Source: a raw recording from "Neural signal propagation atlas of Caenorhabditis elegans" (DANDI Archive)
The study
The authors stimulate single head neurons of C. elegans with light, one at a time, while imaging calcium across the head, to measure how activity passes between neurons and compare this with the anatomical wiring.

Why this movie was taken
It is a 59 s excerpt of one of many recordings made for the atlas; it was not chosen for its content and may be uneventful. Worm 61 is an immobilized, awake young adult, wild-type background (AML462), with nuclear GCaMP6s (brighter = more calcium) and the light-activated actuator GUR-3/PRDX-2 throughout its neurons. Left: fluorescence; small spots are neuronal nuclei, much larger blobs probably not neurons. Right: dF/F against the first 7 s, orange up, blue down, saturating at ±60%, each frame averaged with the one before. A ring marks the laser's aim from 3 s before each pulse, red during it: ADER at 7.5-8.0 s, AQR at 39.8-40.3 s. Each frame is a maximum projection of about 25 planes, 2 volumes/s, so depth is lost and nuclei can overlap. Motion and bleaching are uncorrected; movement gives paired orange and blue edges, and a flash only during a pulse may be laser artefact. Scale not recorded; view may be rotated or mirrored.

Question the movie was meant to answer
Does calcium change in the targeted neuron or in any others after each pulse, and if so where, when and in which direction?

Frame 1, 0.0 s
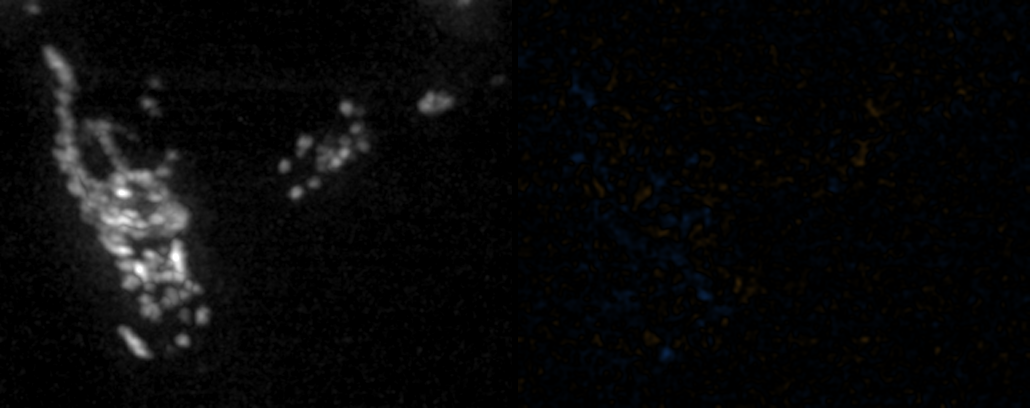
The head nervous system of an awake, immobilized worm is at rest before stimulation. GCaMP6s in the neuronal nuclei reports calcium that follows electrical activity with some delay, because calcium must rise in the cell and reach the nucleus. Many C. elegans neurons signal by graded voltage changes, passing activity through chemical synapses, gap junctions and released neuropeptides.

The densely packed nuclei are probably the head ganglia around the nerve ring, and the chain trailing from them may be the start of the ventral cord. The smaller group across the gap I cannot assign with confidence.

The pulses will drive GUR-3/PRDX-2, a light- and peroxide-sensing system that depolarizes neurons. The first target is ADER, a dopaminergic mechanosensory neuron; the second is AQR, which in other work senses oxygen and contacts the body fluid. Any reply elsewhere could be direct, relayed or peptide-borne, and suppression is as possible as excitation.

No target ring is present yet, and dF/F shows only faint, scattered deviations of both signs, with no nucleus clearly active. This frame belongs to its own baseline, so small deviations are expected. Unequal nuclear brightness may reflect reporter expression or overlap as much as resting calcium.

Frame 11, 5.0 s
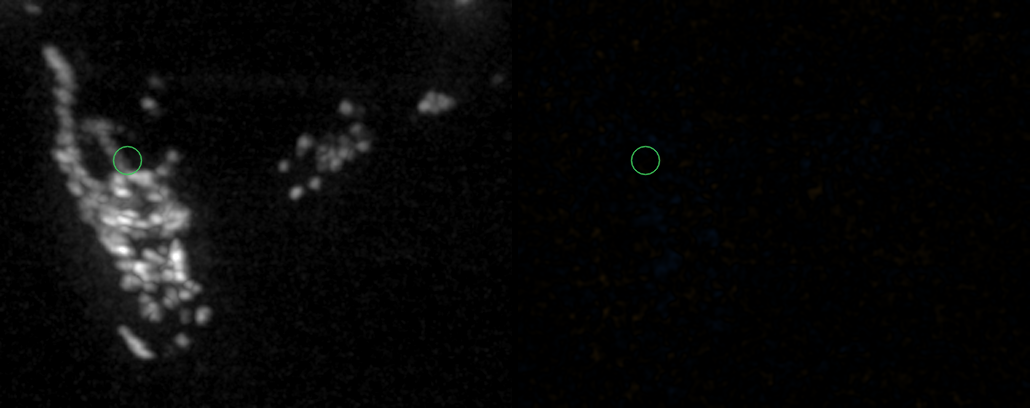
The head network stays quiet as the laser is aimed at ADER, with the pulse still to come. No nucleus brightens or dims in a sustained way, and the faint dF/F patches at the start shrink and swap places instead of staying with particular cells, as expected from slight movement and noise rather than calcium signals. In other recordings, immobilized worms often show spontaneous activity lasting many seconds; none is evident here, though this stretch lies within its own baseline, which would hide steady activity.

The ring sits at the edge of the dense ganglion, beside a strand of nuclei, where little GCaMP6s signal stands out. ADER is therefore either dim, perhaps from low resting calcium or weak expression, or hard to separate from its neighbours in projection. A rise there should be judged against this dark background, while changes in the bright nuclei next to it would not necessarily belong to ADER.

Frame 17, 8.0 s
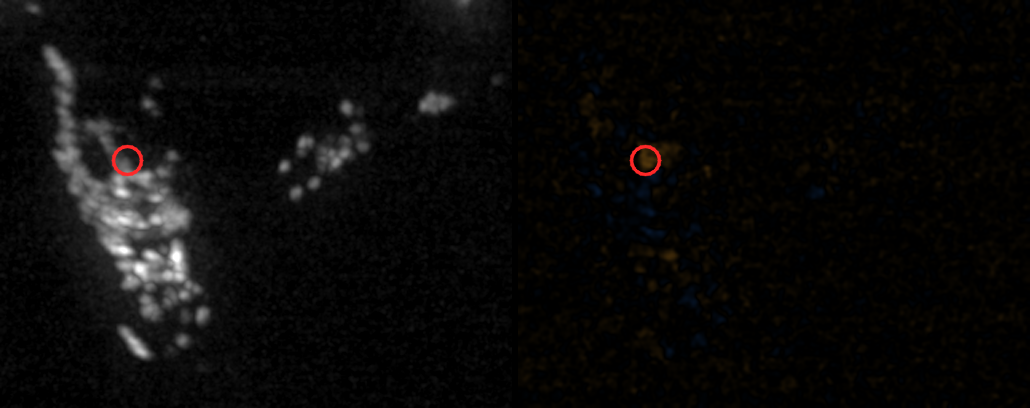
ADER is being driven by the laser, and the first candidate response appears at the target. A weak dF/F increase starts at the ring as the pulse begins and is stronger by 8.0 s, where the cell had been flat. In other work, light or the peroxide it produces acts through PRDX-2 and GUR-3 to depolarize the neuron, which would open voltage-gated calcium channels and let calcium build up toward the nucleus.

That this is ADER's calcium is still unproven: the increase coincides with the pulse, spreads past the ring over a neighbouring spot, and comes with a faint rise across the empty background, so laser light may contribute. Real GCaMP6s signal should outlast the pulse by seconds.

No other neuron clearly responds. The mixed increases and decreases through the ganglion resemble those already present at 7.0 s, before the pulse, and fit slight tissue movement rather than transmitted excitation or inhibition.

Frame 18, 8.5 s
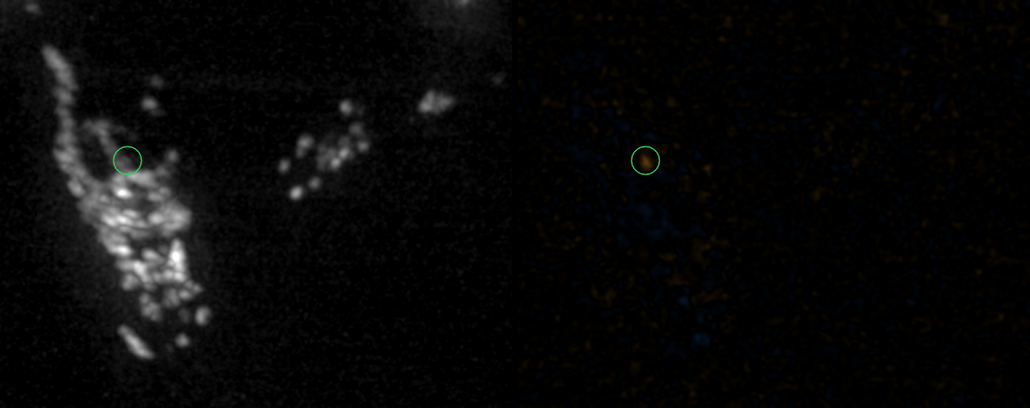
ADER may now be the source of what remains: the pulse has ended, yet a dF/F increase persists at the target, weaker overall than at 8.0 s but shrunk to a compact, nucleus-sized spot. The broader increase that spilled onto the neighbouring spot has gone, as has the faint background lift, so those were probably laser light. In the single volume at 8.5 s the target is still about 30% above its earlier level, roughly half of its value during the pulse, which would fit calcium beginning to reach ADER's nucleus after GUR-3/PRDX-2 depolarized the cell.

The evidence is incomplete, because this rests on one dim volume and each dF/F frame also includes the one before it, so pulse light carries over; a rise that lasts further would settle it. The nucleus is still barely visible in raw GCaMP6s fluorescence.

No follower neuron is evident. The weak decreases in the ganglion beside ADER are diffuse and have shifted since 8.0 s, so they do not support inhibition. Half a second is also early for a relayed nuclear calcium signal, and slower replies remain possible.

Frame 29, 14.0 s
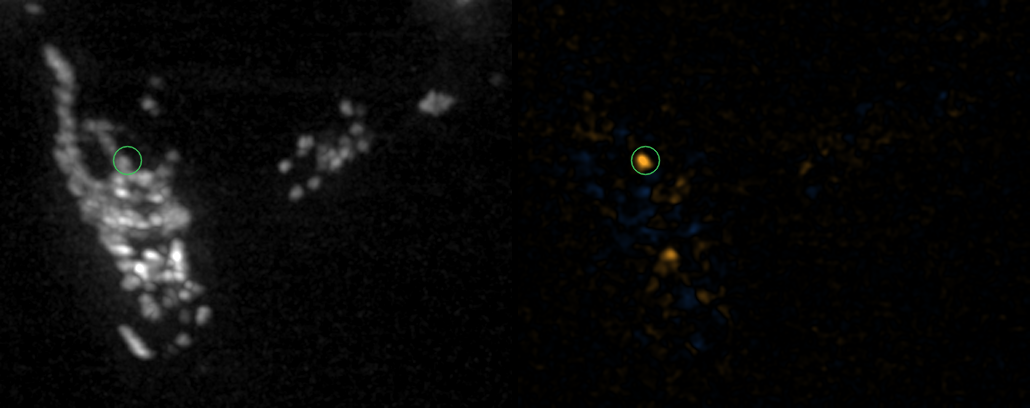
ADER is now clearly active, but its main response came late: the target was close to baseline by 9.5 s, only weakly raised at 10.0–11.0 s, then nearly doubled by 11.5 s and stands at more than twice its resting brightness from 12.0 to 14.0 s. The small signal at 8.5 s did not last, so much of it was probably laser light carried over by averaging. The later rise is compact, sustained and visible in raw GCaMP6s fluorescence, so it fits nuclear calcium. The lag of about four seconds could reflect slow GUR-3/PRDX-2 activation, gradual depolarization before calcium channels open, or calcium's delay in reaching the nucleus. In another recording of this dataset a targeted ASJL neuron also climbed over several seconds after its pulse, so a slow rise is not peculiar to ADER; a spontaneous event cannot be excluded from one pulse.

Deeper in the ganglion, a second nucleus-sized spot brightens at 14.0 s. It also appeared weakly at 9.5 and 11.0 s and faded between, so it is only a candidate follower. A nucleus farther along is weakly raised from 9.5 s onward, but it had flickered upward before the pulse too. Weak decreases recur beside ADER, but their mixed, shifting pattern does not distinguish inhibition from movement.

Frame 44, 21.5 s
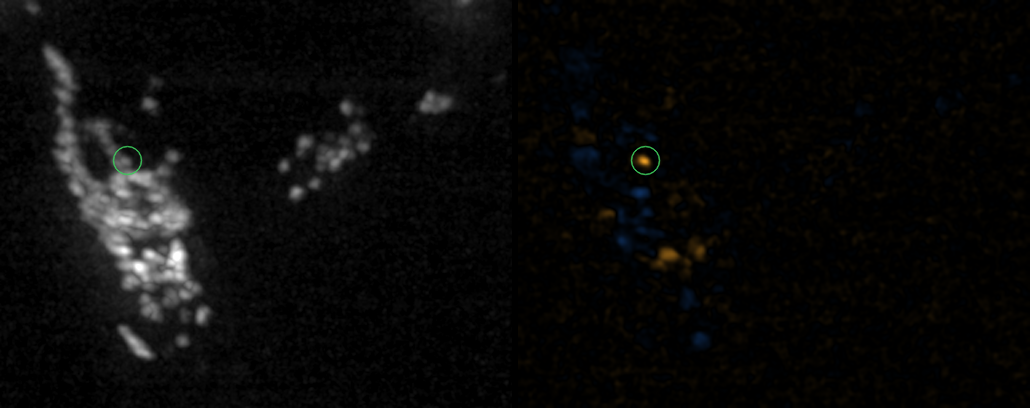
ADER holds its raised calcium for several seconds and is now starting to recover: it stays at more than twice its resting brightness from 14 to 19 s, then weakens by 21.5 s without returning to baseline. This long plateau, well after the pulse, rules out laser light as its source. It probably reflects depolarization that outlasts the light, perhaps through lingering peroxide acting on GUR-3/PRDX-2, plus slow calcium clearance and GCaMP6s decay.

The deeper candidate follower disappears at 15.0 s, returns at 16.5 s and flickers strongly through 21.5 s. A bright neighbour joins it from about 18.5 s and holds a steadier increase of 20–30%. Slow excitation, synaptic or dopaminergic, is possible, but spontaneous activity or slight movement in these crowded nuclei would look similar. The nucleus farther along that was weakly raised since 9.5 s falls back to baseline by about 20 s.

A small, isolated nucleus at the far end of the ganglion dims progressively to about 25–30% below its starting level, and the nucleus just inside the ganglion from ADER begins to dim from 19.5 s. Whole-head fluorescence is unchanged, so bleaching is not the cause; the far nucleus also stays in place, so falling calcium is a real possibility, though nothing links it to ADER.

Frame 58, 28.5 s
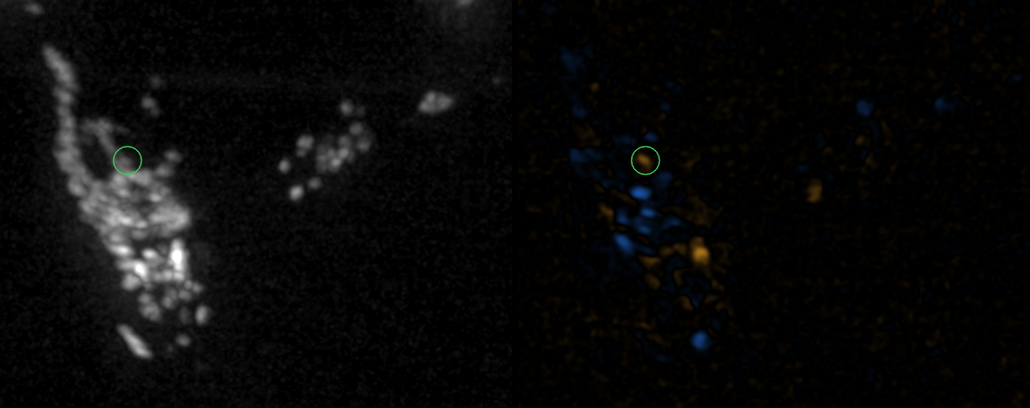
ADER continues its recovery, as calcium probably leaves its nucleus once depolarization subsides. It is still nearly twice its resting brightness at 24.0 s, drops by 25.0 s and then holds about 50% above rest through 28.5 s, roughly a third of its peak, extending the decline under way at 21.5 s.

The two deeper candidates now behave differently. One waxes and wanes, fading almost completely by 28.5 s, as movement among crowded nuclei could produce. The bright one persists and strengthens to about 40–45% while ADER declines, which fits real activity: a slow, possibly modulatory reply or a spontaneous event.

The decreases beside ADER deepen in fixed places, to almost half their starting brightness in the nucleus just inside the ganglion, as does that in the small far nucleus. One nucleus in the separate group also dims by about a quarter. The head as a whole has lost only about 2% of its fluorescence, too little for bleaching to explain this, and these nuclei fade without moving sideways. Falling calcium through inhibition or loss of tonic drive is therefore a fair reading; displacement in depth remains the alternative.

Another nucleus in the separate group begins to brighten around 27.5–28.5 s. Some twenty seconds after the pulse, its link to ADER is weak.

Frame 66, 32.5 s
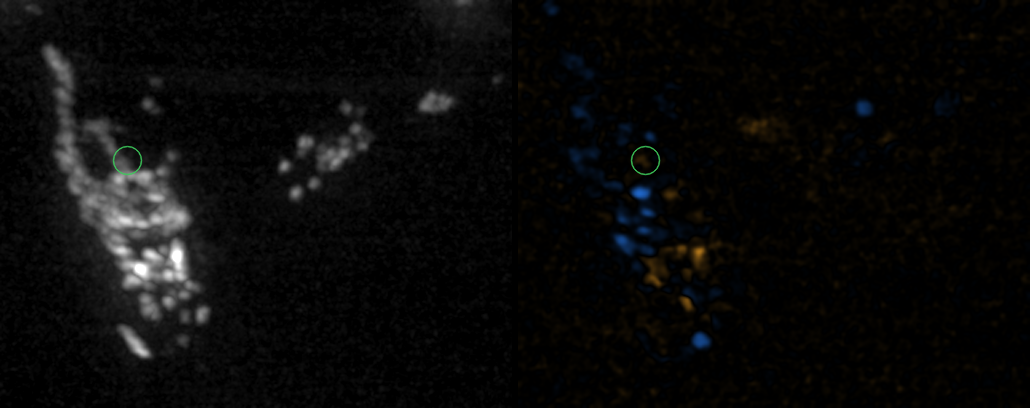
ADER has almost finished its response: the remaining dF/F increase fades from 28.5 s to a faint trace by 31–32.5 s, about 25 s after the pulse. Calcium clearance and slow closing of the GUR-3/PRDX-2 pathway probably set this long tail.

The bright deeper candidate remains raised by about 35–45% as ADER returns toward rest, dipping only briefly at 31.0 s. A nucleus across the deep ganglion climbs from about 20% at 29.5 s to about 40% by 30.5–31.5 s, as several neighbours brighten beside a patch of decrease. That mix looks partly like tissue shift, so neither increase can be taken as certain activity. The nucleus across the gap fades by about 31 s, so its brightening was a brief fluctuation.

The decreases beside ADER and in the small far nucleus are now near half of starting brightness, and one in the separate group deepens. They persist as ADER quiets, so they do not simply follow its calcium. Bleaching is too small across the head to cause them; lowered calcium in these neurons or displacement in depth would.

A diffuse haze appears at 32.0 s between the two groups, where no nucleus is visible, so it is probably non-neuronal tissue or moving material.

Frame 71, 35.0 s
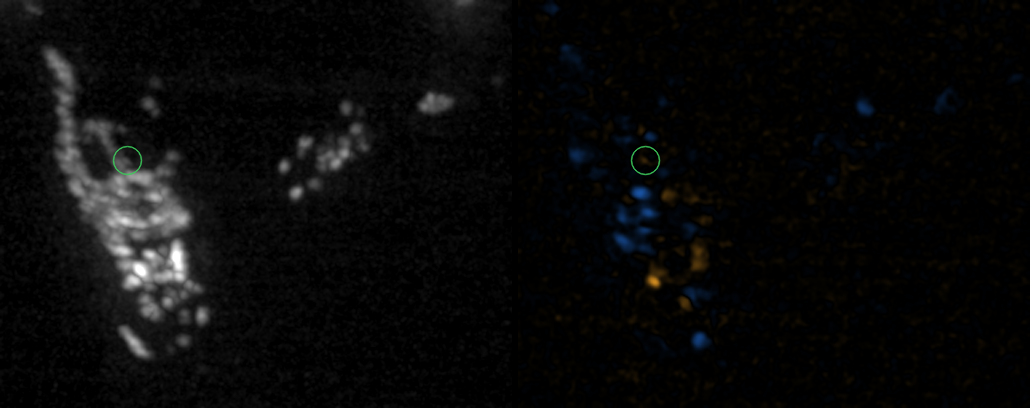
ADER is essentially back at its resting calcium: its remaining dF/F increase fades to almost nothing by 34.0 s, and the trace at 34.5–35.0 s is no larger than background flicker. Roughly 27 s after the pulse, the cell has probably cleared its calcium and little GUR-3/PRDX-2 drive remains.

The deeper ganglion does not settle with it. The broad increase shared by several nuclei at 33.0 s breaks up, leaving one compact spot that sharpens to about 75% above its starting level at 35.0 s while the bright nucleus across from it weakens and changes shape. The sharpening spot has been raised since about 30 s, which spontaneous calcium in one neuron could do, though an adjoining increase and decrease nearby point to some tissue shift. A late reply to ADER seems unlikely.

The decreases beside ADER and in the small far nucleus persist as ADER rests, so they do not track its activity. They are far larger than the few percent lost by the head as a whole, so they reflect lowered calcium or displacement in depth, not bleaching. The haze vanishes by 33.0 s, confirming it was transient. AQR's pulse will therefore meet an already uneven baseline.

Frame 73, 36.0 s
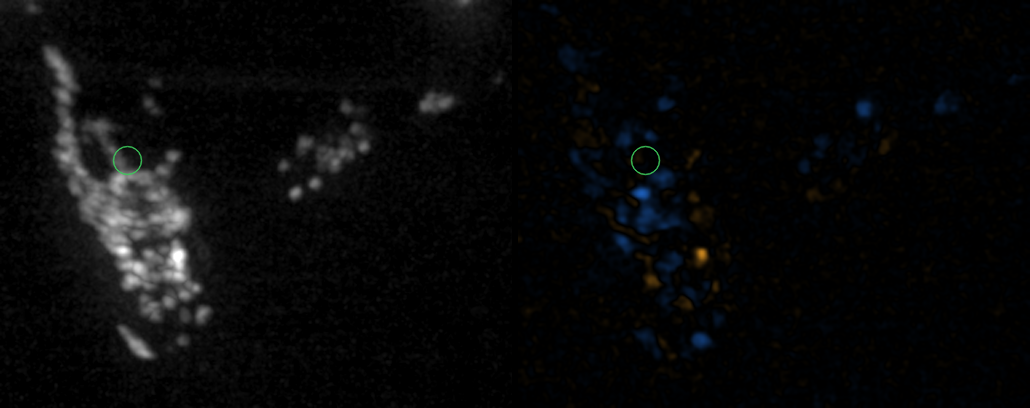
The head probably twitches slightly in its mount rather than changing its neural activity: an awake worm's body-wall or pharyngeal muscles can still strain against immobilization. In the single volume at 36.0 s the whole main ganglion dims by about 5% and the separate group by more, while thin paired increases and decreases run along the nuclear chain and through the main ganglion. A change shared by both groups at once, with nuclei altering shape or sharpness in raw GCaMP6s fluorescence but hardly moving sideways, fits movement partly through depth better than signals crossing synapses.

The deeper spot that had sharpened by 35.0 s drops to about 30% above its start, while the bright nucleus across from it tightens into the strongest increase. Because this coincides with the shared dimming, it says little about calcium in either neuron; spontaneous activity in both remains possible.

ADER stays near rest. The decreases next to it spread and merge during the twitch, so their growth is poor evidence of inhibition; the small far nucleus stays decreased. AQR's pulse is still to come, and small changes just beforehand will be hard to interpret.

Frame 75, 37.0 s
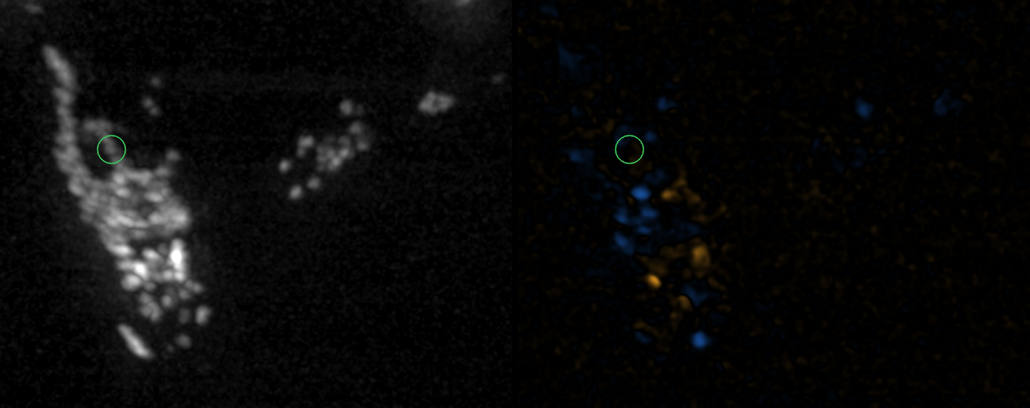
AQR is at rest as the laser is aimed at it, almost three seconds before its pulse. A dim nucleus lies within the ring, with no sustained dF/F change, so a later calcium rise should start from a quiet baseline. AQR lies very close to ADER, which also remains near rest; specificity will depend on whether the two cells can be separated, including in depth, which this projection hides.

The rest of the head recovers from the twitch. Its fluorescence returns at 36.5 s, so the deep nuclei that appear to brighten together are only regaining their earlier level. By 37.0 s the deep spot that dipped at 36.0 s is again more than 50% above its start, and the bright nucleus across the ganglion holds about 30%. Their increases have therefore outlasted the disturbance, which suits sustained activity better than a relay of excitation, although slow displacement remains possible. The paired changes along the nuclear chain fade and the separate group calms. The decreases near ADER and in the small far nucleus persist, the one nearest ADER becoming slightly shallower, and all predate any AQR drive.

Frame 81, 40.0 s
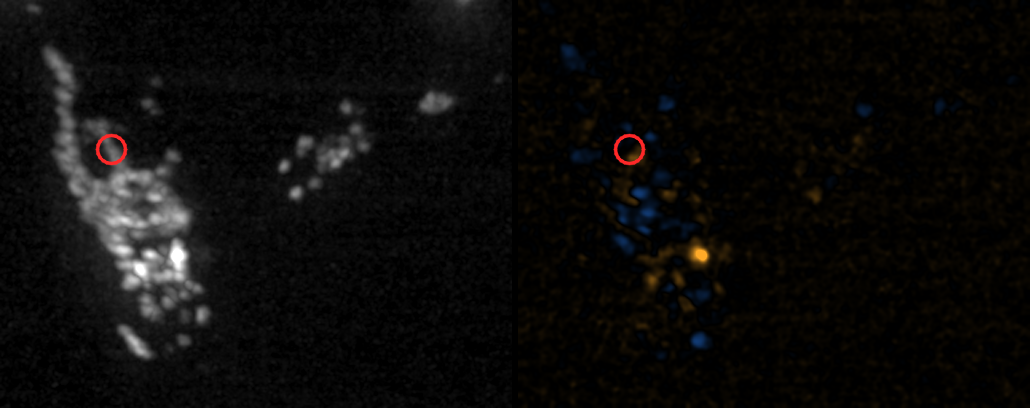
One bright nucleus deep in the ganglion probably fires a spontaneous calcium rise just before AQR is driven. Its increase is broad and moderate through 39.0 s, then becomes compact and much stronger at 39.5 s, before the pulse, and strengthens again by 40.0 s. With only one step of that growth overlapping the pulse, AQR cannot have started it. No matching decrease flanks the nucleus, which favours calcium over a shift, but it also tightened and relaxed around 36 s, so slight movement through depth remains possible.

AQR stays flat until its pulse, when a weak dF/F increase appears at one edge of the ring. As with ADER, this may be laser light rather than calcium driven through GUR-3/PRDX-2; only a rise outlasting the pulse would show that the cell responded.

The decreases between AQR and the deep nuclei, and in the small far nucleus, persist from before the pulse. Thin paired changes returning beside the former suggest that the tissue is still shifting slightly.

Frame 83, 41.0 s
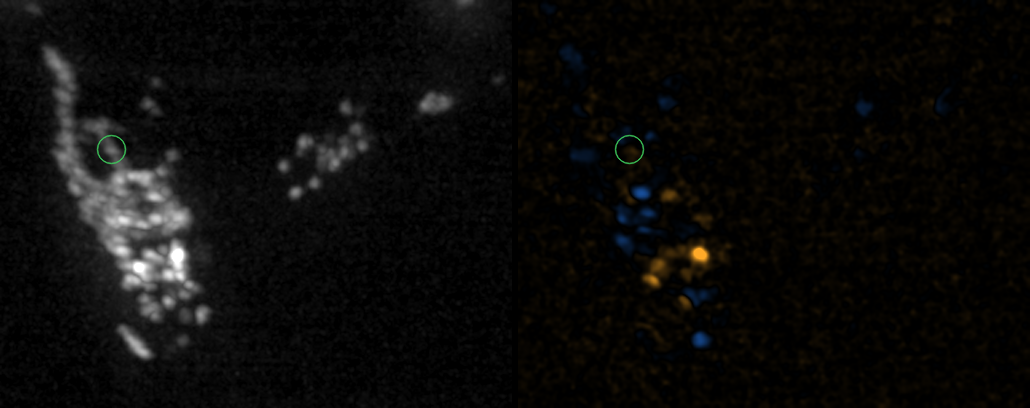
AQR may be starting to respond. Its weak dF/F increase grows slightly at 40.5 s and looks fainter by 41.0 s, but the averaging with the previous volume hides the trend: in the volume at 41.0 s itself, after the pulse, the nucleus is about 30% brighter than in the seconds before, and the signal has moved from the ring's edge onto the nucleus. Calcium driven through GUR-3/PRDX-2 would do this, and sooner than in ADER, which rose only about four seconds after its pulse. One volume is not enough, and a faint lift of the empty background still lingers; persistence would decide.

The deep nucleus that rose before the pulse holds its strong increase, as expected if slow GCaMP6s is reporting a spontaneous calcium event. Across the deep ganglion, two adjoining spots strengthen through 41.0 s. One was already raised before the pulse, and nuclei in the main ganglion become sharper in raw fluorescence at the same time, so movement through depth is likelier than excitation by AQR.

Some diffuse decreases between AQR and the deep nuclei shrink or vanish, which also fits a shift; the compact ones and the small far nucleus stay low, with no new inhibition evident.

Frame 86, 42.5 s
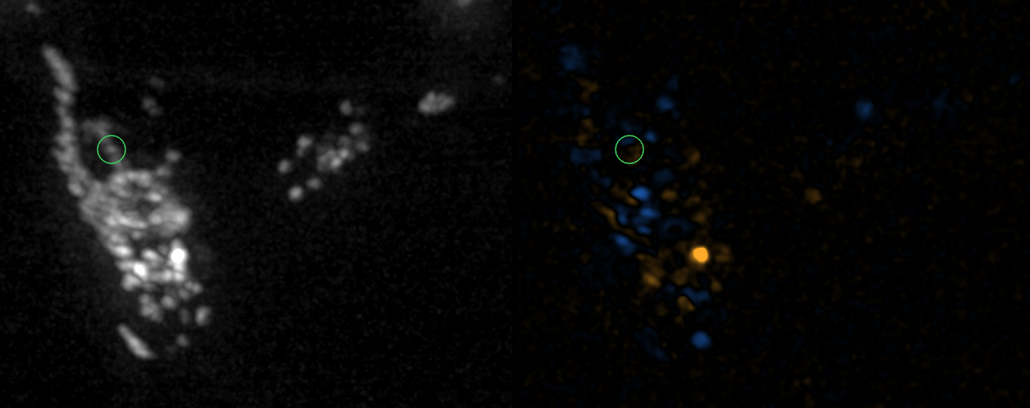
AQR now shows a small calcium response. Its nucleus is about 30% above its pre-pulse level at 41.0 and 41.5 s, when the faint background lift has already gone, and remains about 10–15% above it at 42.0–42.5 s. The increase is confined to the nucleus, whose centre has not moved, so displacement is an unlikely cause despite a slight decrease along the ring's edge. The response is far weaker than ADER's, as modest GUR-3/PRDX-2 drive or a slightly off-centre aim would give.

The deep nucleus that rose before the pulse stays strongly raised and compact while the adjoining spots peak around 41.5 s and weaken. This separation favours a sustained spontaneous calcium event in that neuron over a shift shared with its neighbours. The neighbours' quick fading gives little support to excitation by AQR.

One nucleus in the separate group brightens faintly at 41.5 s, peaks at 42.0 s and is already weaker by 42.5 s. Its timing allows a reply to AQR, but a similarly small rise in that group faded earlier, so it is only a candidate. Thin paired changes spread through the main ganglion by 42.5 s, indicating renewed movement; the lasting decreases show no clear new inhibition.

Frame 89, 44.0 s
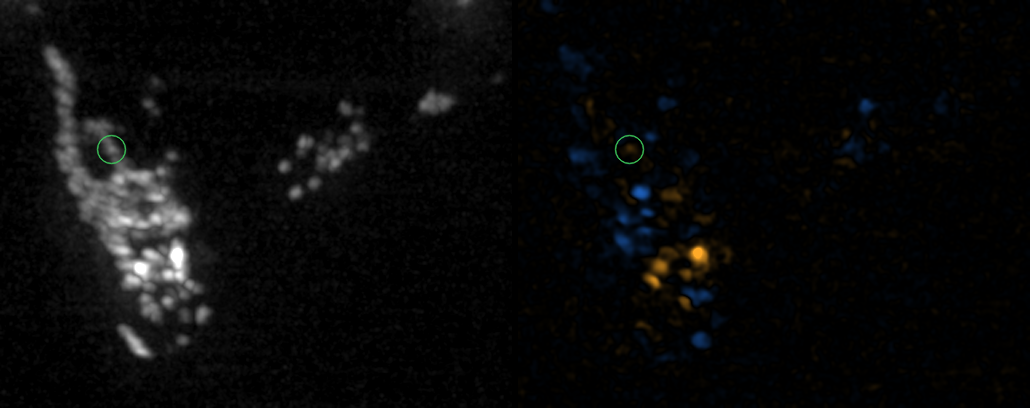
AQR keeps its small calcium increase and it strengthens again: its nucleus is about 15% above the pre-pulse level at 43.0 s and over 30% at 44.0 s, when the dF/F trace gathers into a central spot and the decrease along the ring's edge disappears. Nearly four seconds after the pulse, this cannot be laser light. Weak but continuing GUR-3/PRDX-2 drive would explain it; a spontaneous change that happened to start with the pulse, or a shift in depth, cannot be excluded from one trial.

The deep nucleus keeps its strong increase through 43.5 s and its spot shrinks slightly at 44.0 s, with no clear loss of calcium. Two spots across the deep ganglion strengthen over the last second. Excitation by AQR is possible, but they rose and fell around 41.5 s, and nuclei in the main ganglion change shape in raw fluorescence, so movement through depth is likelier.

The candidate in the separate group fades by 44.0 s as its neighbours show mixed changes, then mostly decreases, weakening the case for a reply. The lasting decreases near AQR persist without clear new inhibition.

